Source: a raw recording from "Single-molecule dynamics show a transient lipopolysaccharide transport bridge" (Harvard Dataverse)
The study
The authors label one subunit of the machine (LptA, B, C, D or E) with a dye and film single molecules by TIRF microscopy, which lights only the side of each cell next to the coverslip. The bacteria are inferred to be live Escherichia coli. From general knowledge, these proteins carry LPS from the inner to the outer membrane.

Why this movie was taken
It is one of many recordings, some made for tracking and others, like this one, for spot lifetimes. Grey shows labelled LptA, the periplasmic subunit (tag and exact dye unknown), in untreated cells. There is one panel, no cell outlines and no recorded stimulus. 150 frames, 0.50 s apart, cover 0 to 74.8 s, the start of a 200 s recording; the exposure is unknown. A spot-rich 30.7 µm square was cropped and enlarged (0.080 µm per pixel), lightly smoothed, static background subtracted, with fixed contrast; the brightest objects saturate. There is no bleach or drift correction. Spots are diffraction-limited and can also vanish by bleaching, blinking or leaving the lit zone; some may be dye on the glass. Brightness and spot counts cannot be compared between movies.

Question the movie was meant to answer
How long do individual LptA spots remain visible, and do they stay in place or move?

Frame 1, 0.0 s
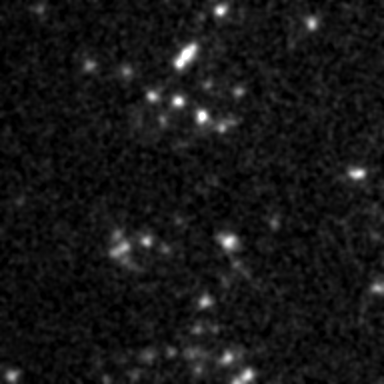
LptA is the periplasmic link in the chain that moves LPS from the inner membrane to the outer leaflet of the outer membrane. From other work, the inner-membrane LptB2FG complex extracts LPS using ATP hydrolysed by LptB and passes it through LptC to LptA. LptA, alone or as a short oligomer, spans the periplasm and docks on the LptD/LptE translocon. LptA is soluble, so a free molecule should diffuse quickly and smear out, whereas one held in a bridge should stay put and form a sharp spot. The experiment asks how long such spots last, which bounds how long a bridge holds its LptA, since bleaching and blinking also end spots.

At the start, many labelled LptA molecules already look localised: sharp, well-separated spots of differing brightness fit molecules held still during the exposure, though some may be dye on the glass. Close groups with faint haze between them probably belong to single cells, the haze perhaps being mobile or out-of-focus LptA. One saturated, elongated object about 2 µm long is roughly cell-sized and holds at least two unresolved peaks, so it probably contains several molecules, or a heavily labelled cell or aggregate. One frame cannot show binding or movement; persistence in place will be the test.

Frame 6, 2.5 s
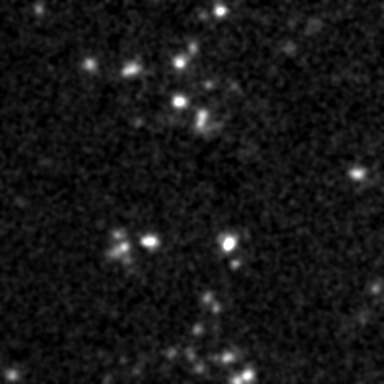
LptA appears to be in two states: some molecules are held for seconds while others come and go. Several bright spots, including ones near the edges of the field, keep their positions through all 2.5 s, as expected for LptA held in a bridge, although dye on the glass would also persist. Two spots in the upper cluster vanish between 0.5 and 1.0 s, and an isolated one fades to haze by 2.5 s. Such losses could be release, bleaching, blinking or exit from the lit zone.

The roughly 2 µm elongated object loses much of its signal between 0.5 and 1.0 s, leaving two fixed peaks of unequal brightness about 1.7 µm apart. That favours a few molecules along one cell over a dense aggregate. Two other spots brighten and elongate by 2.5 s, so a second LptA probably became visible beside each, by arriving or leaving a dark state. Patches beside the persistent spots sharpen and blur between frames, probably reflecting mobile LptA that pauses only briefly.

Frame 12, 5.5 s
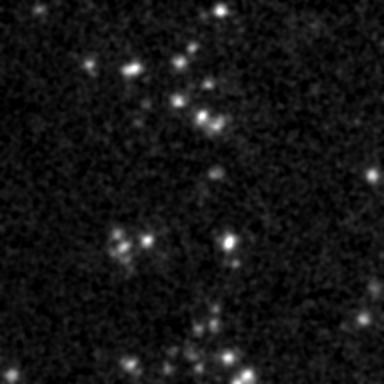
LptA keeps exchanging between held and unheld states, with lost molecules partly balanced by newly visible ones. Near the cluster at the lower edge, a spot forms at 4.0 to 4.5 s and stays through 5.5 s; another near the right edge sharpens by 4.5 s and also stays. Both could be LptA captured into bridges, or dye leaving a dark state.

The saturated spot beside the left-centre cluster dims sharply by 3.0 s, leaving one compact peak that briefly doubles at 4.5 s. A second LptA therefore probably visits for under a second beside one that is held. The bright right-edge spot fades by 3.5 s, and a sharp spot appears about 1.2 µm away at 5.5 s. This could be one LptA released and recaptured, or two molecules; neighbours stay fixed, so drift is not the cause. A spot below the upper cluster is visible at 4.5 s, gone at 5.0 s and back in place at 5.5 s, so disappearance need not mean release. Several long-lived spots have now held position for 5.5 s.

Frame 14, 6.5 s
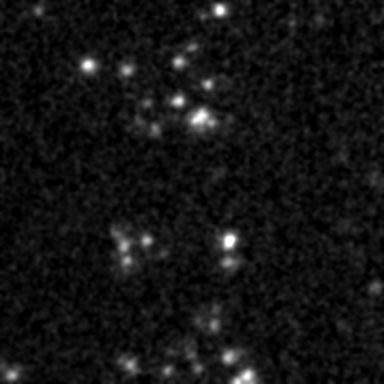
Labelled LptA is being lost from some sites while neighbouring molecules stay held, as expected if each site turns over independently. Two well-separated spots near the right edge are gone by 6.5 s: the upper is still bright at 6.0 s, then disappears within one frame interval, while the lower has already dimmed at 6.0 s. The abrupt loss fits a single LptA being released or its dye bleaching, and brightness alone cannot separate these. The elongated pair in the upper cluster collapses between 6.0 and 6.5 s to one dimmer peak at its left end, so probably one of two nearby LptA molecules was lost.

Elsewhere, LptA signal is gained. The spot at the cluster's left end brightens strongly in place, perhaps as a second molecule joins or leaves a dark state. Another spot is sharp only at 6.0 s, leaving faint haze, perhaps a brief LptA pause. Beside the bright central pair, LptA signal disappears on one side and reappears by 6.5 s, suggesting repeated visits or blinking.

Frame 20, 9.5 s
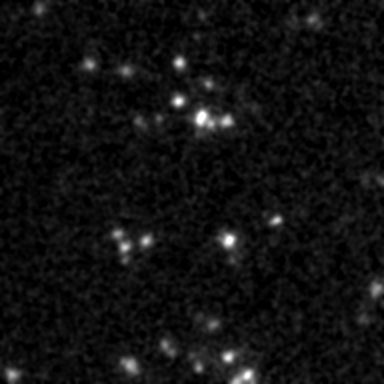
LptA held at one site can be lost in a single step after seconds of stable signal. The bright molecule at the upper edge stays fixed and bright through 9.0 s, then is gone at 9.5 s. This fits release or bleaching of one dye, though leaving the lit zone is also possible. The isolated spot left of the upper cluster instead drops from its 6.5 s peak at 7.0 s, then weakens gradually in place to about its earlier level. A second unresolved LptA probably made only a brief visit beside one that remains.

New LptA also becomes localised. Right of the bright central spot, where there was almost no signal, a spot appears at 8.5 s and persists in place through 9.5 s, perhaps a capture or a dye leaving a dark state. At the upper cluster's right end, LptA signal appears at 8.0 s, is nearly lost at 9.0 s and returns to the same place at 9.5 s. Blinking or repeated capture at one site would both explain this, so short gaps could make apparent lifetimes too brief.

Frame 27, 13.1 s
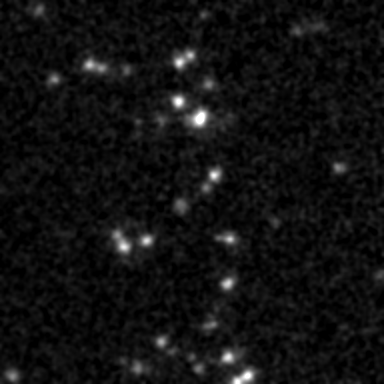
Labelled LptA now returns to a place seen before and also becomes localised in new ones, while established sites continue to lose molecules. Below the upper cluster, a sharp spot appears at 12.6 s and stays in place at 13.1 s. It lies within about 0.2 µm of the flickering spot of 4.5 to 6.0 s, after some 6 s with little signal there, so either one site has been refilled or a dye has left a long dark state. At 13.1 s two weaker spots join it in a line about 3.7 µm long, perhaps LptA in one cell.

The bright central site drops by 10.0 s to a dimmer spot, as expected if one of several unresolved LptA molecules was released or bleached. The remaining peak sits about 0.4 µm to one side of the earlier one, so two molecules probably lay side by side. Faint signal stretches below it for about 3 µm at 11.0 s, and a sharp spot forms near that far end at 13.1 s, possibly mobile LptA being captured.

At the upper cluster's right end, LptA signal returns at 11.0 s about 0.5 µm from its earlier peak, then fades again. This favours movement or another molecule over simple blinking. Lower right of the central site, a spot bright at 12.0 s is gone by 13.1 s, another brief stay.

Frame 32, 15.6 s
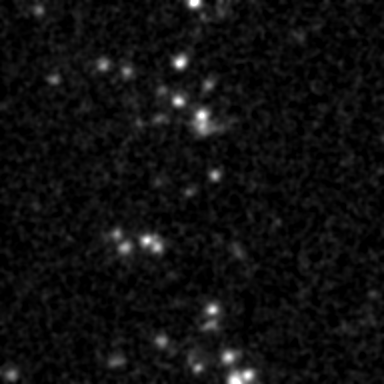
Labelled LptA now appears to switch between moving along a cell and being held there. In the line below the upper cluster, the brightest molecule stays put throughout, while the signal farthest from it appears about 1.7 µm closer at 13.6 s, forms a compact spot at 14.1 s, smears along the same line at 14.6 s and is gone by 15.1 s. One LptA diffusing in the periplasm, pausing and moving on, would explain this and supports the single-cell reading, though without cell outlines different molecules remain possible.

The isolated central site, occupied since the start, dims at 13.6 s and is empty by 14.6 s, leaving only weak signal about 0.8 µm beside it; its last LptA has been released or bleached. In the upper cluster, beneath its right-hand bright molecule, a curved band of haze about 3 µm long at 15.1 s gathers into a patch by 15.6 s, probably mobile LptA slowing or being captured.

Other held LptA turns over: a spot above the lower cluster dims at 14.6 s and is gone at 15.1 s, as another appears about 2.5 µm away and persists. Movement of one molecule or loss and arrival of two would both fit. A saturated spot also appears at the upper edge at 15.1 s and stays.

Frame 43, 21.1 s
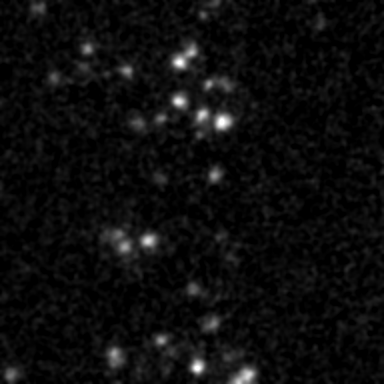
Mobile LptA beneath the right-hand bright molecule of the upper cluster now seems to settle, supporting the earlier capture reading: by 16.6 s the haze has given way to sharp spots on either side of it. Their stays are short. The left signal keeps shifting, by up to about 1 µm, and is lost by 20.1 s. The right spot holds through 18.1 s and dims by 19.1 s, but a second one about 0.7 µm away is already visible beside it at 18.6 s, and that place is the one that brightens at 21.1 s. Two LptA molecules fit this better than release and recapture of one. The bright molecule between them stays fixed; a slight loss of focus at 20.1 to 20.6 s softens the whole field.

LptA stays elsewhere vary widely. The upper-edge molecule that appeared at 15.1 s is gone by 19.1 s, and an isolated one far from its neighbours is seen in one place only from 17.1 to 19.1 s. By contrast, the brightest LptA in the line below the upper cluster has held since 12.6 s, while fainter signal beside it still shifts and smears. Bleaching or blinking could explain losses, but not these changes of place unless other molecules appear.

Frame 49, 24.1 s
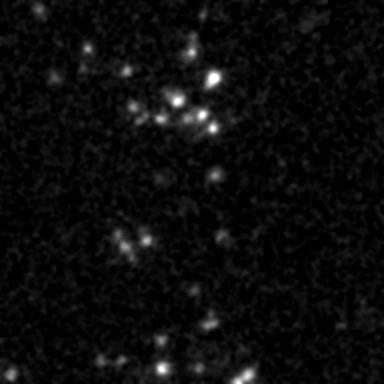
Mobile LptA is now visiting sites very briefly around molecules that stay held. In the upper cluster, the right-hand bright molecule stays fixed while signal around it is rearranged at nearly every time point. The bright spot seen at 21.1 s is gone by 21.6 s, so that stop was very short. Other peaks then appear below, right and left of the held molecule, and below it again at 24.1 s. Bleaching alone cannot do this; pausing mobile LptA can.

At the left end of the same cluster, haze at 22.1 s gathers into a compact spot by 23.1 s that is still there at 24.1 s, probably another capture. In the pair above, one LptA visible since the start dims at 23.1 s and is gone by 23.6 s, consistent with release or bleaching while its neighbour remains. A saturated spot appears at 24.1 s about 0.8 µm from a weaker held LptA.

At the far left, a spot nearly vanishes at 23.1 s and is back in place by 24.1 s, while another 1.6 µm away brightens and then fades. Both are visible at 22.6 s, so blinking or rebinding fits at least as well as one molecule moving. LptA below the upper cluster has now held for about 11.5 s.

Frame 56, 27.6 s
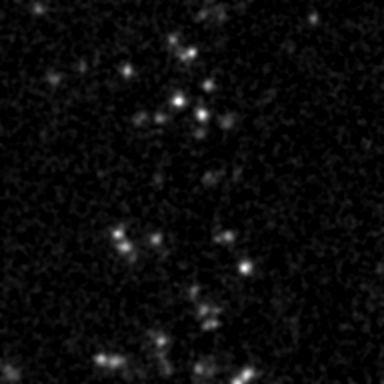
LptA held for many seconds is now being lost as other molecules are captured. The LptA below the upper cluster, fixed since 12.6 s, stays put through 26.6 s, blurs at 27.1 s and leaves only faint, spread signal by 27.6 s, ending a stay of about 14 s. That residual haze fits release into a mobile state, but bleaching that unmasks another mobile LptA would look similar. The bright molecule beside the left-hand cluster, in place since the start, is gone by 25.6 s, a longer stay of about 25 s.

The saturated spot of 24.1 s lasts only 1 to 2 s: it dims by 25.1 s and is gone by 26.1 s, while the weaker LptA beside it remains. The bright site in the lower cluster dims by 26.1 s and is lost by 26.6 s, probably two molecules leaving or bleaching in turn.

Captures continue. At the central site, empty since about 14.6 s, LptA is sharp again from 27.1 s, about 0.3 µm from the earlier place, so either the site or one beside it has been filled. Lower right of it, LptA appears at 26.6 s where none was visible, then brightens in place. Around the two bright upper-cluster molecules, which do not move, haze partly gathers into patches by 27.6 s.

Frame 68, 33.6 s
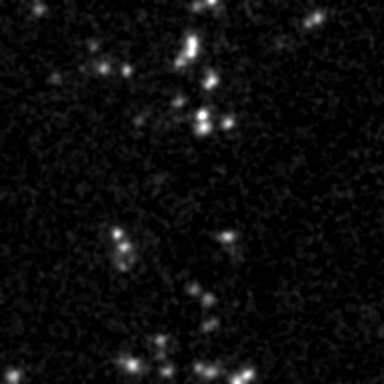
LptA keeps turning over site by site, some sites losing molecules in steps while others hold on. The left-hand bright site of the upper cluster, in place since the start, holds through 29.6 s, falls within one interval to half its signal or less at 30.1 s, and then stays at that level in the same place. One of at least two unresolved LptA molecules was probably released or bleached. The bright isolated molecule in the lower half is gone by 28.6 s. A weaker spot appears about 0.8 µm away at 29.1 s and lasts to 33.1 s, either recapture or another LptA.

The right-hand bright molecule of the upper cluster remains fixed while its neighbour's signal is compact below it at 28.6 s, lower right at 31.6 s, smeared at 32.6 s and compact below again at 33.6 s. Mobile LptA pausing repeatedly explains this better than bleaching.

LptA also newly localises at the top of the upper cluster by 30.6 s and persists. Two isolated spots seen at 30.6 and 31.6 s are gone by 33.6 s, short stays. The left-hand pair holds throughout, though its neighbour brightens at 31.6 s and vanishes by 32.6 s.

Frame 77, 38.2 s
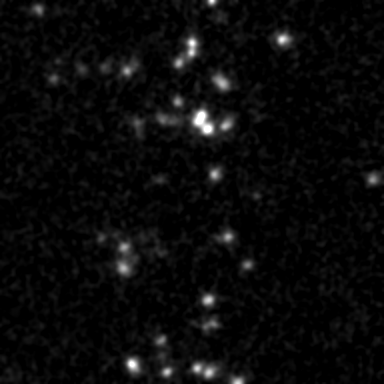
LptA now shows a likely release, move and recapture, while some of the longest stays so far end. The upper-right pair stays in place through 36.6 s. At 37.1 s only a smear remains, shifted toward its lower left, and from 37.6 s a compact spot sits about 3 µm from the pair, beyond the smear. One mobile LptA, perhaps crossing a single cell, would link these steps, though bleaching plus a new molecule remains possible.

Two molecules in place since the start are lost after 35 to 37 s. One near the lower edge disappears within one interval at 35.6 s, as expected for release or bleaching of one dye. The other, in the upper cluster, fades after 36.6 s as brighter LptA appears 0.8 to 1.2 µm beside it.

Beside the right-hand bright molecule of the upper cluster, the neighbour is lost by 34.1 s. LptA signal then passes through a spot and haze before a saturated spot forms at 36.6 s and stays through 38.2 s, a longer stop than its recent ones.

Other visits are brief: extra LptA brightens the top of the cluster at 36.6 to 37.1 s, then leaves or goes dark. The top molecule of the left-hand pair is lost by 34.1 s while its neighbour stays, ending the persistence noted earlier.

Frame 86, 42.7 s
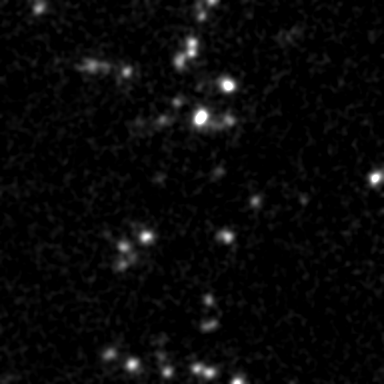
LptA keeps shuttling between held and mobile states, and the upper-right group now supports the earlier single-cell reading. The spot proposed as a recapture at 38.2 s is gone by 39.2 s, when LptA reappears about 3 µm away, within 0.1 µm of the former pair's outer place, and stays through 41.2 s. It is gone by 42.2 s, leaving only faint haze between the two places at 42.7 s. Bleaching could explain the losses, but not this renewed signal.

Beside the right-hand bright molecule of the upper cluster, the saturated neighbour shifts about 0.5 µm at 39.7 s and fades by 41.2 s, ending a stop of several seconds. The held site brightens sharply at 42.2 s, so a second LptA was probably captured too close to resolve, or left a dark state. Just above, LptA is nearly lost at 40.2 s, returns by 40.7 s about 0.7 µm away and moves back by a similar distance at 42.7 s. Blinking of one dye cannot explain this alternation; two nearby stopping places or two molecules can.

At lower left, LptA appears by 38.7 s about 1.7 µm from a held site and remains there with some flicker. The held site dims only partly and recovers by 41.2 s, so no transfer between them is needed.

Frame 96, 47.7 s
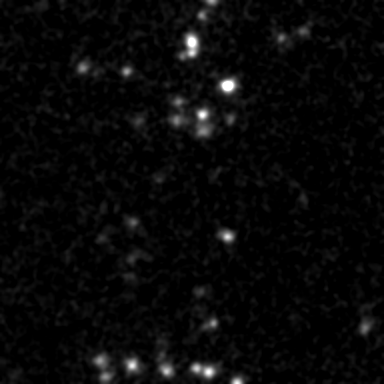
LptA continues to make short stops around longer-held molecules. The second LptA proposed at 42.2 s was a brief visitor: the right-hand bright site of the upper cluster stays extra bright through 44.2 s, then by 45.2 s keeps a dimmer molecule in place. About 1.8 µm to its left, LptA is compact from 43.7 to 44.2 s and then lost, while signal below and right repeatedly smears and regathers. The LptA held at the central site likewise gains a neighbour about 1 µm away, brightest at 44.2 to 44.7 s and gone by 46.2 s.

In the upper-right group, LptA appears near one end, then about 3.5 µm away at 44.2 s, then back at its earlier place by 45.2 s, consistent with shuttling along a cell. Two spots together at 47.7 s, however, suggest at least two LptA, so one molecule need not explain every jump.

Two of the longest stays end. A molecule at the lower edge, in place since the start, is lost between 43.2 and 43.7 s. The last long-held molecule of the left-hand cluster, also there from the start, is gone by 47.2 s. LptA gathers 1 to 2 µm from these cluster sites at 46.7 s, but only weak signal remains at 47.7 s. Release or bleaching could explain each loss.

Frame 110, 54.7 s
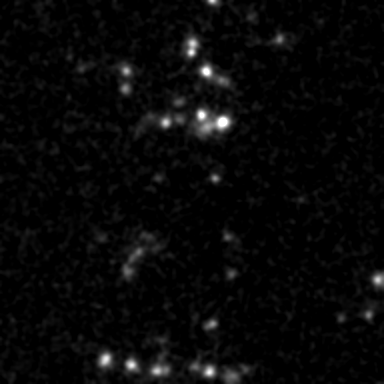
LptA is held at one site while another is captured nearby, a sequence that needs two molecules. Above the right-hand bright molecule of the upper cluster, the one with the restless neighbours, a saturated site persists through 51.2 s and is lost by 52.2 s. About 2 µm away, LptA appears at 50.2 s, before that loss, so transfer between the sites cannot explain the arrival. It stays in place through 54.7 s; its dip at 53.2 to 53.7 s is shared by other held spots during a short loss of focus, so it does not show blinking or release.

Right of the restless-neighbour molecule, LptA stays compact about 2.3 µm from it through 52.2 s, with haze around it at 51.2 s. By 53.7 s the spot is bright about 0.5 µm nearer, and it is saturated by 54.7 s. This is probably recapture or additional LptA. To the left, diffuse signal gathers into a compact spot at 54.7 s, another likely capture.

The left-hand cluster still contains LptA after its earlier losses: haze becomes a curved band about 3 µm long by 54.7 s, suggesting movement along a cell. At the right edge, signal seen at 52.2 s is absent at 53.7 s and back near the same place at 54.7 s, again favouring blinking or rebinding.

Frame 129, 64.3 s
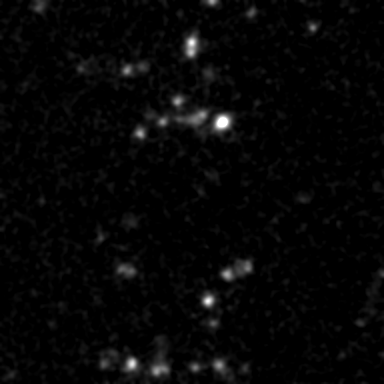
LptA is now leaving some of its longest-held sites. The molecule with the restless neighbours, in place since the start, stays bright through 61.2 s, dims in stages from 61.7 s and gives way to an elongated smear by 64.3 s. Staged loss suggests more than one LptA was held there; release into a mobile state fits, though bleaching that exposes other mobile LptA would look similar. The LptA held at the central site since 27.1 s is gone by 55.2 s, after about 28 s. The saturated site to the right of the restless-neighbour molecule has stayed in place since 53.7 s, outlasting most earlier stops there, while signal below and between the two gathers and disperses.

Above, a bright LptA is lost between 57.2 and 57.7 s. Signal about 1.7 µm away sharpens by 59.2 s, but haze was already there at 54.7 s, so another molecule could explain it. At the left end of the lower row, held LptA dims by 62.8 s and leaves a diffuse patch.

Captures continue too: the left-hand cluster's curved band scatters, then gathers into a compact patch by 62.8 to 64.3 s. In the lower half, LptA appears at 62.8 s and brightens in place by 64.3 s.

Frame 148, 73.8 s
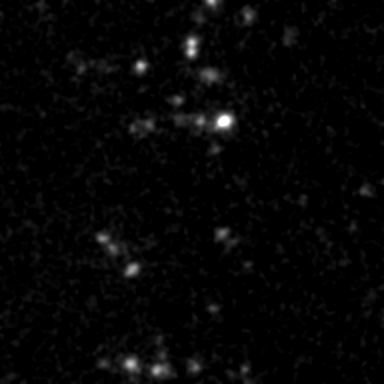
LptA mobility now stands out against a few firmly held sites. The saturated site right of the centre has stayed put for about 20 s, and the close pair above it has not moved either. Other long stays end: a molecule in the upper-left row, held in one place since about 5 s, fades after 65.8 s and is gone by 66.8 s, and one in the lower half, held for over 30 s, is gone by 67.8 s. Release or bleaching would fit both.

About 1.2 µm from where the restless-neighbour molecule had been held, LptA is sharp by 67.3 s, stays nearby through 71.8 s and disperses by 72.3 s. This is a new place, so recapture close by or a different molecule could explain it. Below the saturated site, LptA seen from 67.3 s moves in steps of up to about 0.5 µm within a region about 1.1 µm across before dimming at 73.8 s, so it is probably loosely confined rather than locked in a bridge.

Between them and the lower half, a bright LptA appears at 65.3 s about 4 µm from the earlier patch, is lost by 69.3 s, and weaker signal then changes place repeatedly, suggesting movement along a cell. The left-hand cluster's patch weakens, then LptA brightens there by 72.3 s and holds. The LptA first seen at 62.8 s is gone by 69.3 s.

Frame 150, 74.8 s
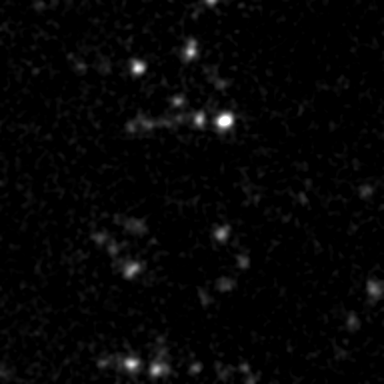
LptA ends this excerpt still divided between held and mobile molecules. The saturated site right of the centre has stayed put for about 21 s and is still present, so its true lifetime is longer. In the upper cluster, the left-hand bright site of the first frame still holds LptA in the same place, at the lower level it reached at 30.1 s. In the close pair nearby, the upper molecule dims sharply at 74.8 s while the lower one remains. This could be release, bleaching or the start of a blink.

About 2 µm left of the saturated site, LptA sharpens by 74.3 s and holds, while patches farther left spread into a band about 4 µm long by 74.8 s, probably mobile LptA running along a cell. The loosely confined signal below the saturated site is gone by 74.3 s. Near the right edge, a smear at 74.3 s gathers into a patch by 74.8 s, a possible capture.

Overall, LptA spots last from under a second to tens of seconds, and at least four places stay lit for about 60 to 75 s. The diffuse background and the number of spots both fall during the recording, so bleaching adds to the losses. Changes of position support real mobility, but bleaching, blinking and possible dye on the glass keep these visible times from being bridge lifetimes.

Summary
LptA is the periplasmic link that, from other work, forms the bridge carrying LPS from LptC to the LptD/LptE translocon. Here labelled LptA behaved as at least two populations: sharp, fixed spots, probably molecules held in bridges, and haze or shifting patches, probably mobile LptA. Sites turned over independently. Some lost signal within one frame interval (upper edge, 9.5 s), and others dimmed in steps. The left-hand bright site of the upper cluster fell to half or less at 30.1 s and then kept that level to the end. New spots formed throughout, for example below the upper cluster at 12.6 s, where LptA stayed about 14 s. Signal repeatedly gathered and dispersed around the upper-cluster molecule with restless neighbours, itself fixed until about 61 s. In the upper-right group, signal alternated between places about 3 µm apart (36.6 to 47.7 s), suggesting movement along a cell. Many of the molecules held at the start were lost one by one, while diffuse background and spot number fell, so bleaching contributed to the losses.

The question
The movie answers this partly. Visible stays ranged from under a second to the whole excerpt. Brief stops around the restless-neighbour molecule often lasted 0.5 to 2 s. Some thirty fixed places stayed lit for about 20 s or more, and at least four for about 60 to 75 s. These held position to within about 0.1 µm, so drift was negligible. Brightness steps mean that some held several labels in turn or together, and the longest could include dye on the glass. Many spots stay in place; other signal appears to move, most clearly at 13.1 to 15.1, 36.6 to 45.2 and 67.3 to 73.8 s. Bleaching, blinking, dye on glass and missing outlines prevent these durations from being read as bridge lifetimes.

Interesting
1. Reused sites. In the upper-right group, LptA kept returning to one place within about 0.1 µm (for example at 39.2 and 45.2 s) after signal had appeared about 3 µm away. Between 32 and 50 s the two places were mostly lit one at a time: 26 of 36 time points showed one alone and 4 showed both. Below the upper cluster, one place was lit at 4.5 to 6.0 s and again from 12.6 s. A stable translocon could recapture LptA repeatedly. Moderate confidence in the reuse, low in the cause, since blinking could contribute. Test: two-colour imaging with LptD, comparing returns with randomised positions and fixed-cell blinking.

2. A possible intermediate state. LptA below the final saturated site moved in steps of up to about 0.5 µm within about 1.1 µm (67.3 to 73.8 s), neither fixed nor spread along a cell. It could be bound to mobile LptC or an incomplete bridge. Low to moderate confidence. Test: faster tracking with labelled LptC, and LptA mutants that cannot bind it.

3. A refilled central site. The central place was occupied to about 14 s, empty for about 12 s, then held LptA from 27.1 to 54.7 s without visible movement, about 0.3 µm from the first. The peak near there at 72.3 to 74.8 s lies closer to a second, weaker place lit around 11 to 26 s. Neighbouring docking sites filled in turn explain this better than one slowly moving complex. Moderate confidence in the gaps, low in the cause. Test: cell outlines and sparse labelling with LptD as a position marker.

